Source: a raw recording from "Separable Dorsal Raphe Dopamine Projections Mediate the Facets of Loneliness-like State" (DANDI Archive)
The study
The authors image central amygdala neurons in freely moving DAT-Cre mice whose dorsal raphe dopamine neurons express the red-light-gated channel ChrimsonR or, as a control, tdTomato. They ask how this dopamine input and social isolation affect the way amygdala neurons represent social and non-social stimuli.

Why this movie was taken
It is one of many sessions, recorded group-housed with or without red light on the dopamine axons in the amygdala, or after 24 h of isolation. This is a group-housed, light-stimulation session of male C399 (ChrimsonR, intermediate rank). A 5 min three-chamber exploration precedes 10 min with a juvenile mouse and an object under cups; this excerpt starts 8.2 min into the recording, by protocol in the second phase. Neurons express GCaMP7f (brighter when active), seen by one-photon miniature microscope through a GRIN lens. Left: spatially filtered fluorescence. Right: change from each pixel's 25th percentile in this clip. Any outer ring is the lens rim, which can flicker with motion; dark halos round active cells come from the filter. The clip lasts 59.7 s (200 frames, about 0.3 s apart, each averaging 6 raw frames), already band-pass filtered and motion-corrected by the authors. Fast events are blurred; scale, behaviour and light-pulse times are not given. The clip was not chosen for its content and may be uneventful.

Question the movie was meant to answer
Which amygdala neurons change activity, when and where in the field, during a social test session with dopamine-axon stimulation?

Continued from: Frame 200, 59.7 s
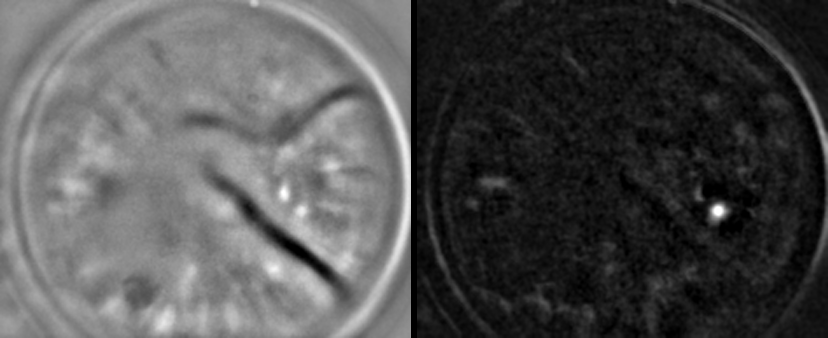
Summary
Central amygdala neurons are mostly GABAergic and inhibit one another; in slices, dorsal raphe dopamine axons excite many of them with glutamate [PMC4752823]. GCaMP7f reports the calcium that enters as they spike. Here a few neurons were active in overlapping episodes lasting seconds, and the nucleus never rose as a whole. Cells active at 0 s weakened by about 40–50% within 4 s, and the bright one across the diagonal vessel was near baseline by about 10 s. One beside it peaked at 5–7 s. A scattered set then joined in sequence: near the lens edge (10–12 s), in the opposite cluster (gradually to 15 s) and on the lower-margin side of the diagonal vessel (13.8–15 s); it waned by 22.5 s. From about 25 s a round neuron beside the compact cell, an elongated neighbour and the bright cell across the vessel rose together, and the round neuron had peaks near 30 and 36 s. One near the upper vessel was active at about 38–44.7 s. The bright cell across the vessel fired again at 45–56 s. From 51.6 s the round neuron climbed to the clip's strongest signal, still high at the end. Repeated tissue displacement, as at 23.7–31.5, 41.7 and 51.3 s, mimicked firing elsewhere.

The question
The movie answers this partly. It shows which neurons changed, when and where. The clearest are the round neuron (about 25–50 s, then 51.6–59.7 s) and the cell across the diagonal vessel (0–9, 27–38 and 45–56 s), followed by single episodes in its two neighbours (5–7 and 15 s), the lens-edge cell (12 s) and the upper-vessel cell (40 s). The opposite-cluster cell was active near 15 s and probably again near 42 s. Weaker signals there and near the rim remain uncertain because displacement produces similar streaks. The movie does not show why cells changed: light-pulse times and behaviour are not given. Scattered cell-sized signals lasting seconds also appear in a light-off clip from this mouse and in a tdTomato clip without red light, so such turnover alone is no evidence of dopamine-axon drive, nor of a response to the juvenile or the object.

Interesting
1. The round neuron had two long episodes, and in the last its calcium kept rising for over 7 s. It may receive persistent input or represent a prolonged behaviour. I am confident of the calcium rise, but not of its cause. Aligning its trace with video and light pulses over the whole session, and comparing tdTomato controls, would test this.

2. The round neuron and the cell across the vessel rose together at 26–30 s but moved oppositely from 52 s. In slices of the lateral central amygdala, about 29% of pairs are connected and one cell's inhibition can halt another's firing [PMC5364643]. Mutual inhibition could explain the second period but not simply the first; shared and separate inputs could explain both. My confidence is low. Cross-correlations of unfiltered, demixed traces against shuffled data, then silencing single cells, would test it.

3. Vessels repeatedly darkened or brightened, often with rim flares. Most of this is probably displacement, but arousal- or movement-linked blood volume could contribute. My confidence is low. Imaging at a haemoglobin-sensitive, calcium-independent wavelength alongside head-motion recording would separate the two.

